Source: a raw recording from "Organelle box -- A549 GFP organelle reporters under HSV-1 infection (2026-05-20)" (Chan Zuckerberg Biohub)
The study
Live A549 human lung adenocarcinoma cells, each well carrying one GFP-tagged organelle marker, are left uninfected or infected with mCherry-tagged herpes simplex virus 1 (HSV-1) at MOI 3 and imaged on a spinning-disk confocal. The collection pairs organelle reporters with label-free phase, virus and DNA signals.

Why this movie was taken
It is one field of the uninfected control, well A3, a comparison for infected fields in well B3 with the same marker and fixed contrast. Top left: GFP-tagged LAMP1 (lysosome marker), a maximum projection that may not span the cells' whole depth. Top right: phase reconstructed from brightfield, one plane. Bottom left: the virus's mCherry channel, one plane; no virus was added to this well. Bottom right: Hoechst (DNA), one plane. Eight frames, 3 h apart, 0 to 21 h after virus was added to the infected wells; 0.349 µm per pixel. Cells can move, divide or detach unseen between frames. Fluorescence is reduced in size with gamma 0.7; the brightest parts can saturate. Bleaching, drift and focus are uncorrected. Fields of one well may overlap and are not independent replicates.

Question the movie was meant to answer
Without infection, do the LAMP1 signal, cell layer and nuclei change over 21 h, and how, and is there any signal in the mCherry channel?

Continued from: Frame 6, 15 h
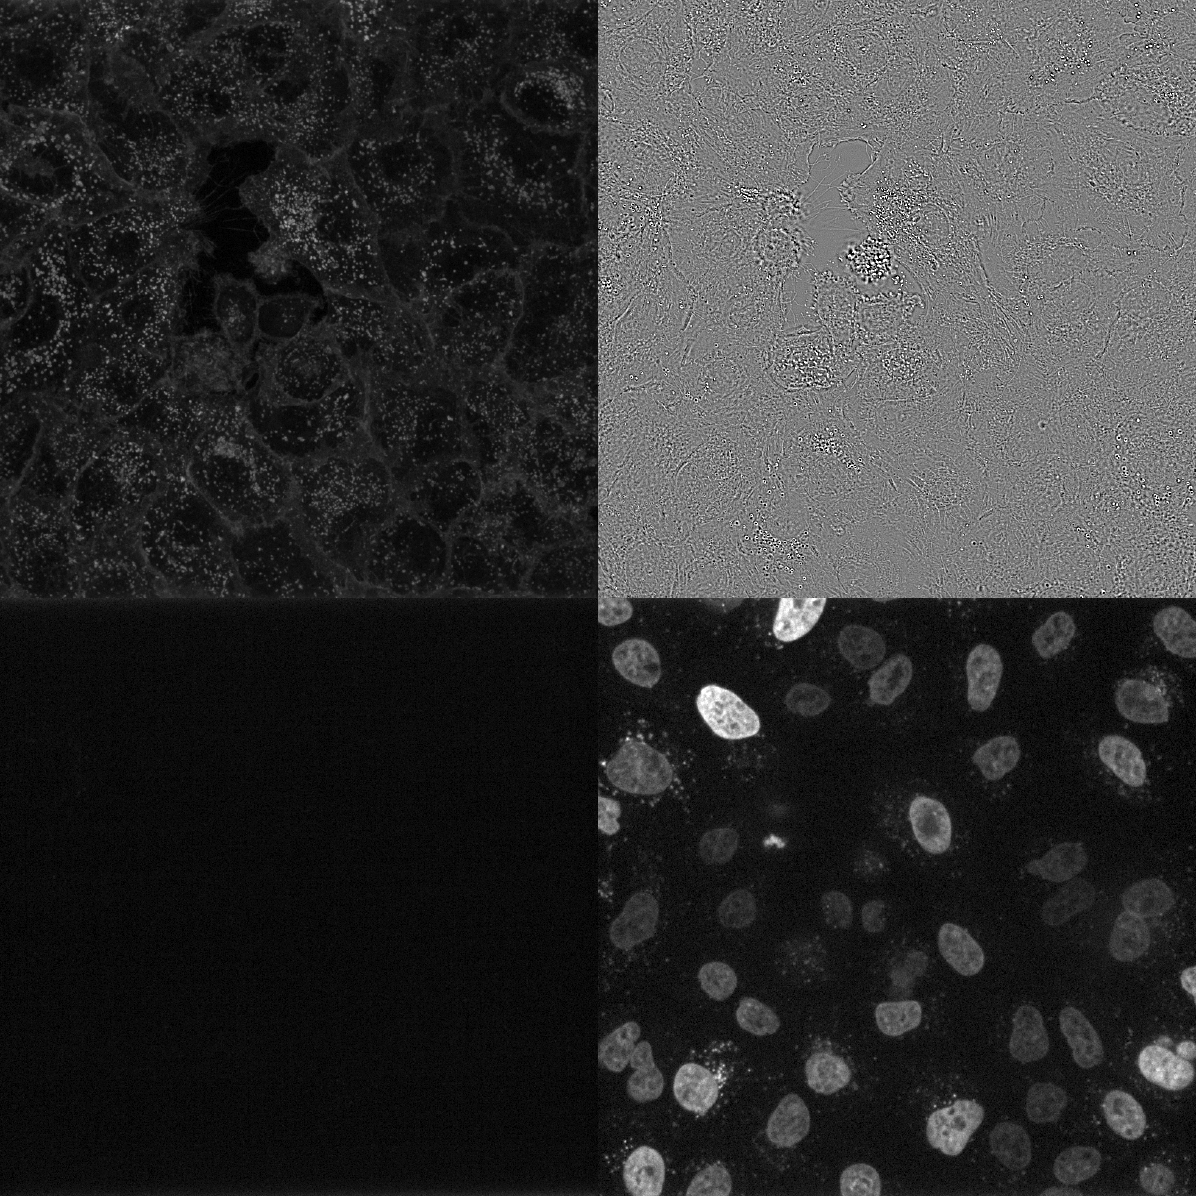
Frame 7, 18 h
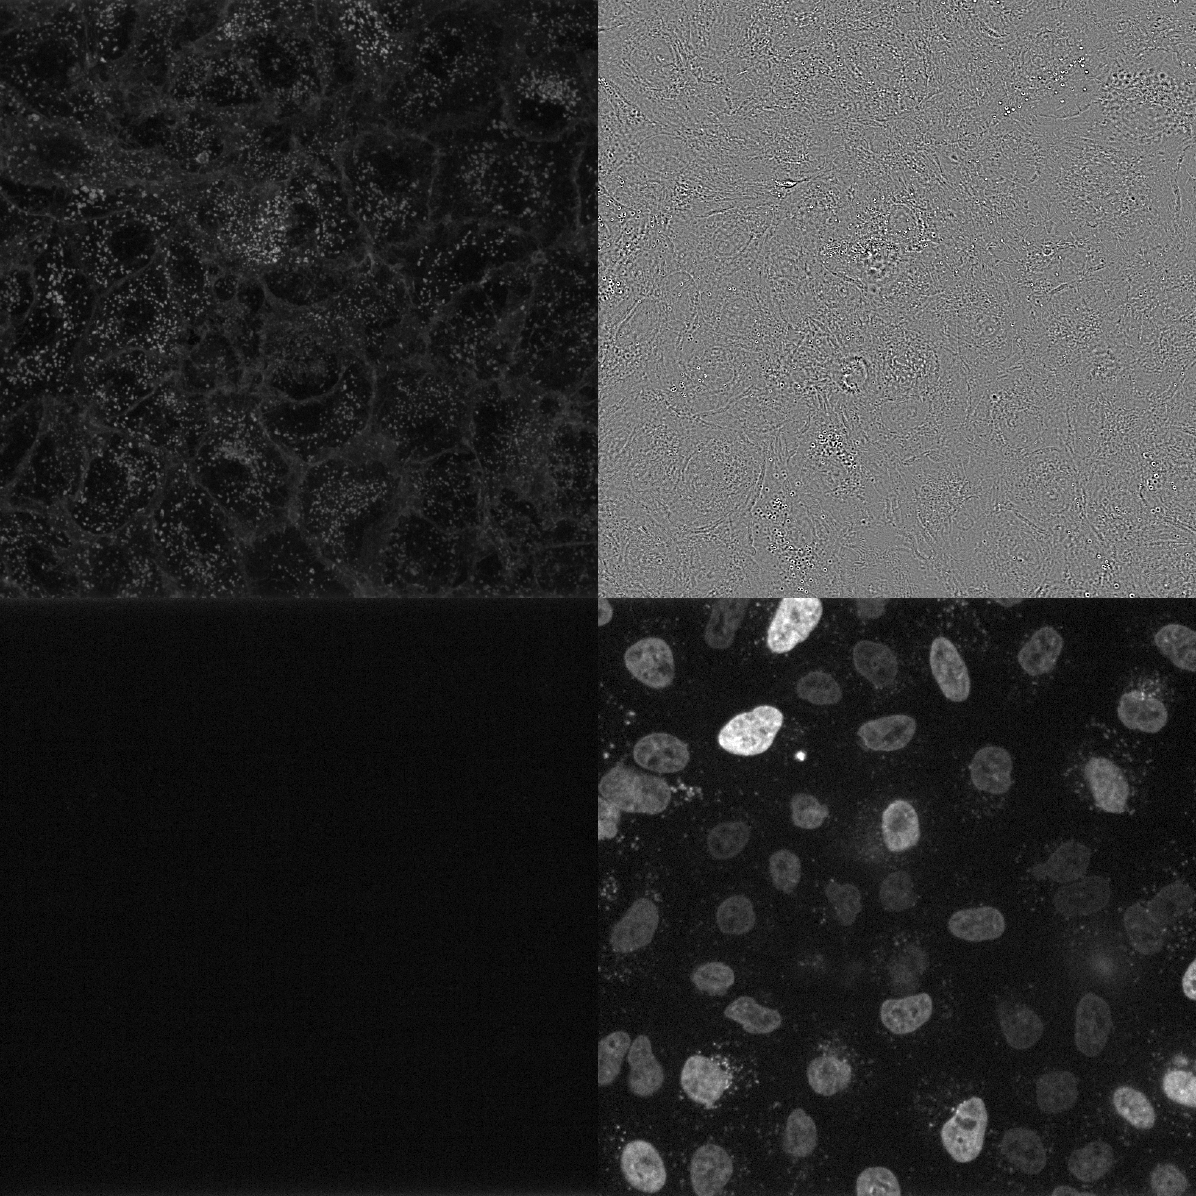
The A549 layer has now sealed its last large gap in this field, helped by cells respreading after mitosis. The condensed chromatin on the gap's left margin is gone, and two small, interphase-textured nuclei now lie in the former opening. They are probably its daughters, which favours mitosis over pyknosis at 15 h and would explain how the retraction-fibre zone refilled so quickly.

Just above them, a tiny, intensely Hoechst-positive body coincides with a small LAMP1-visible ring. This could be an apoptotic fragment, perhaps engulfed by a neighbour; its origin is unseen. The dense beaded cell has become a smaller granular patch beside an intact nucleus, with blurred Hoechst signal. It may have respread, moved over a neighbour or partly detached, so its fate stays open. Another blurred Hoechst patch on the right suggests DNA outside the imaged plane.

LAMP1 now outlines a nearly continuous mosaic of cell borders, while lysosomes remain punctate, dispersed or clustered beside nuclei. mCherry remains without convincing signal.

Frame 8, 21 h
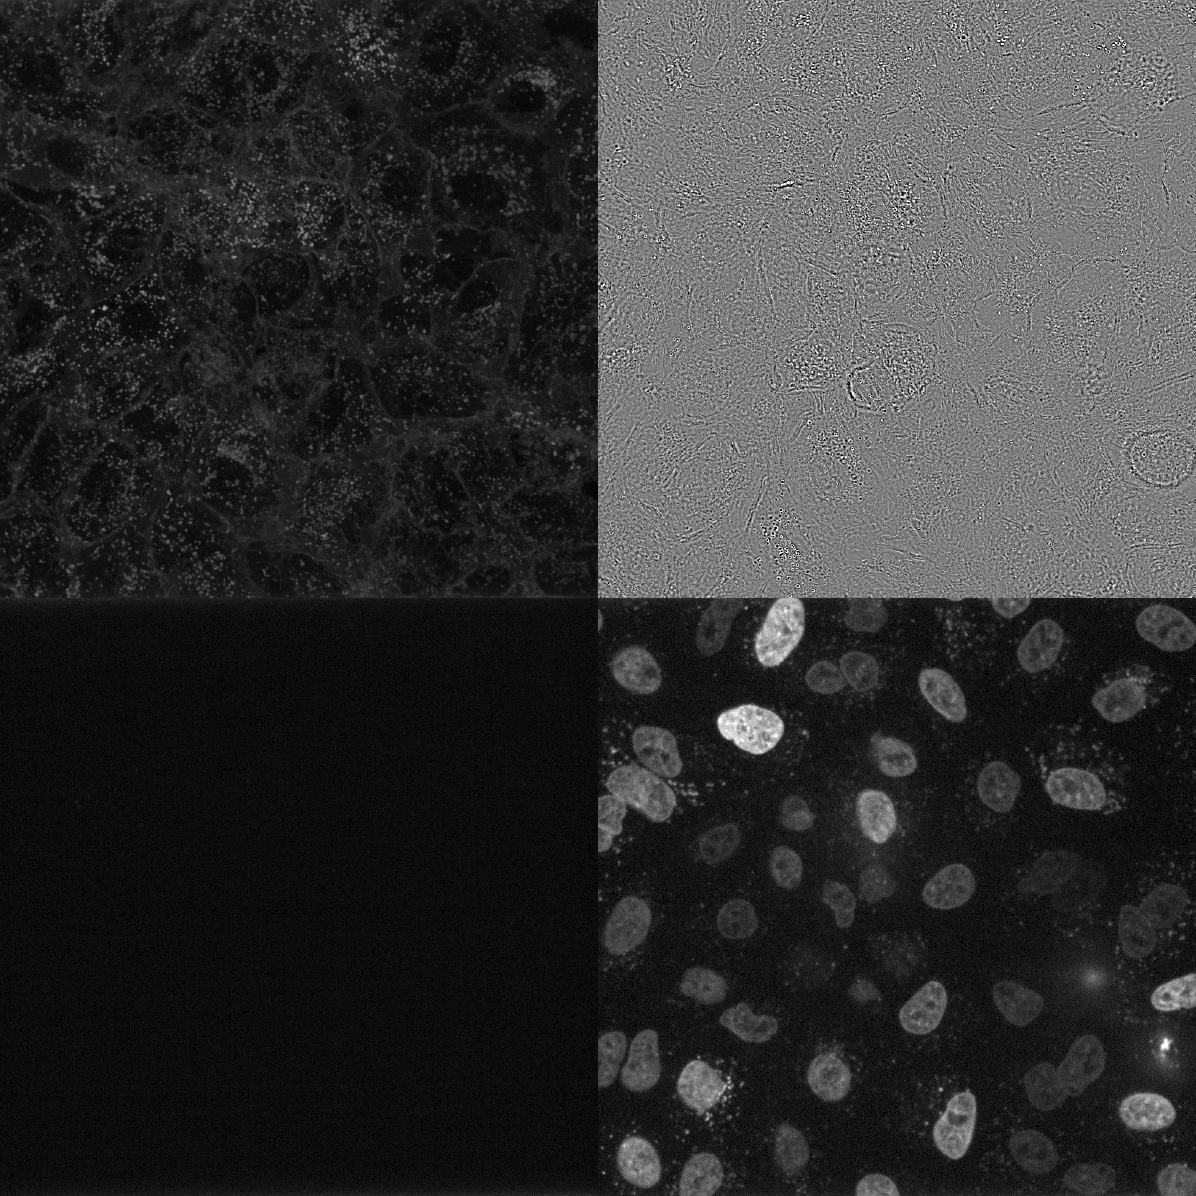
The uninfected layer stays essentially confluent, and its cells keep shifting within it. At the lower right, one cell has rounded up around a small, intensely Hoechst-positive mass with surrounding puncta and haze. It is probably the cell whose nucleus was flanked by small DNA bodies in earlier frames, because that nucleus is no longer seen. This could be mitotic rounding with the chromosomes only partly in plane, but the mass is small and ragged for a metaphase plate, so apoptosis remains as possible and no later frame can decide.

The tiny Hoechst-positive body and its LAMP1-visible ring are no longer seen, with at most a much fainter speck nearby, which fits lysosomal digestion after engulfment, or simple drift away. The dense granular patch beside the intact nucleus has faded in phase, but blurred Hoechst persists there, so the cell may have respread, climbed over its neighbours or be dying. The blurred Hoechst patch on the right has brightened, pointing to DNA above or below the imaged plane. In the centre, a rounded outline still coincides with only Hoechst haze and puncta, suggesting thick or overlapping cells.

Over 21 h, then, crowding, division and remodelled contacts change the layer and nuclei without infection. Lysosomes move with their cells but remain discrete puncta at a steady density of about 110 per 1,000 µm² of cell area, dispersed or perinuclear, and mCherry shows no convincing signal.

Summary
These uninfected A549 cells grow from islands into a continuous epithelial sheet while keeping a dispersed lysosome population. They spread and join neighbours from the start, and bare substrate falls from about 25% of the field (0 h) to 10% (9 h), 3% (12–15 h) and under 1% (18–21 h). Single nuclei give way to smaller pairs in nearly every interval, probably from 0–3 h onward: nuclei in the field rise from about 33 to between 55 and 60, though migration across the field edges contributes. Condensed chromatin appears at 6 and 15 h and interphase nuclei follow each time; after 15 h the two nuclei together carry about the mother's Hoechst signal, which supports mitosis.

Sealing is not steady. A cell retracts at 9 h, and at 15 h one cell divides and another contracts beside the central gap. Strands cross bare substrate both times, and the gaps later refill. The last large gap closes by 18 h. Cell death is not excluded: small condensed DNA bodies appear at 9 and 18 h, and at 21 h one rounded cell with compact chromatin remains mitotic or apoptotic.

LAMP1-positive lysosomes travel with their cells as discrete puncta, dispersed or perinuclear, and a fainter signal marks cell borders. Microtubule transport probably maintains that arrangement, but it is not tested here.

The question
Largely answered for this field. Without infection, the layer goes from open islands to near confluence, nuclei multiply, many become smaller, and several pass through probable mitosis. LAMP1 stays punctate at a steady 108–113 puncta per 1,000 µm² of cell area, with border signal becoming more continuous as cells meet. Its bright puncta lose about a third of their contrast over 21 h while the typical signal across the cells holds. Two other A3 fields lose 40–50%, so the dimming recurs, but bleaching, focus, lysosome change and reporter dilution cannot be separated. Hoechst puncta on lysosomes grow more numerous, probably from dye trapping. mCherry shows a few faint specks on cells, fewer late, and no rise; the same measurement in one B3 field rises clearly from 9 h. That B3 field began confluent and lost cover to about 44% bare, the opposite trend, so starting density was not matched. Crowding, rounding, nuclear shrinkage or LAMP1 dimming in B3 should not be credited to HSV-1 without matched measurement. These fields cannot define well-wide variation.

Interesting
1. Two upper nuclei, probably the same cells throughout, stay far brighter in Hoechst than their neighbours from 0 to 21 h without visibly dividing. They could be polyploid, arrested or poor at dye efflux; A549 cultures contain a Hoechst-excluding, ABCG2-high subpopulation [PMC6000669]. The difference is clear, its cause uncertain. Inhibit ABCG2 with Ko143 and measure fixed-cell DNA content.

2. One or two small DNA bodies sit against one right-edge nucleus from 0 to 18 h, perhaps micronuclei from chromosome missegregation, or lobes of one nucleus. At 21 h that nucleus is gone and a rounded cell with compact chromatin lies nearby, probably the same cell in mitosis or death. Confidence is good for lasting bodies, moderate for the cell's identity, low for origin. Use z-stacks, lamin B1 and cGAS staining, and 5-min imaging with a histone reporter.

3. LAMP1 signal follows retraction fibres (6, 9, 15 h) and cell borders. This suggests reporter at the plasma membrane, from lysosome exocytosis or overexpression; I am fairly confident of membrane labelling, not of the route. Stain unpermeabilised cells for luminal LAMP1, compare parental cells, and block lysosome exocytosis.

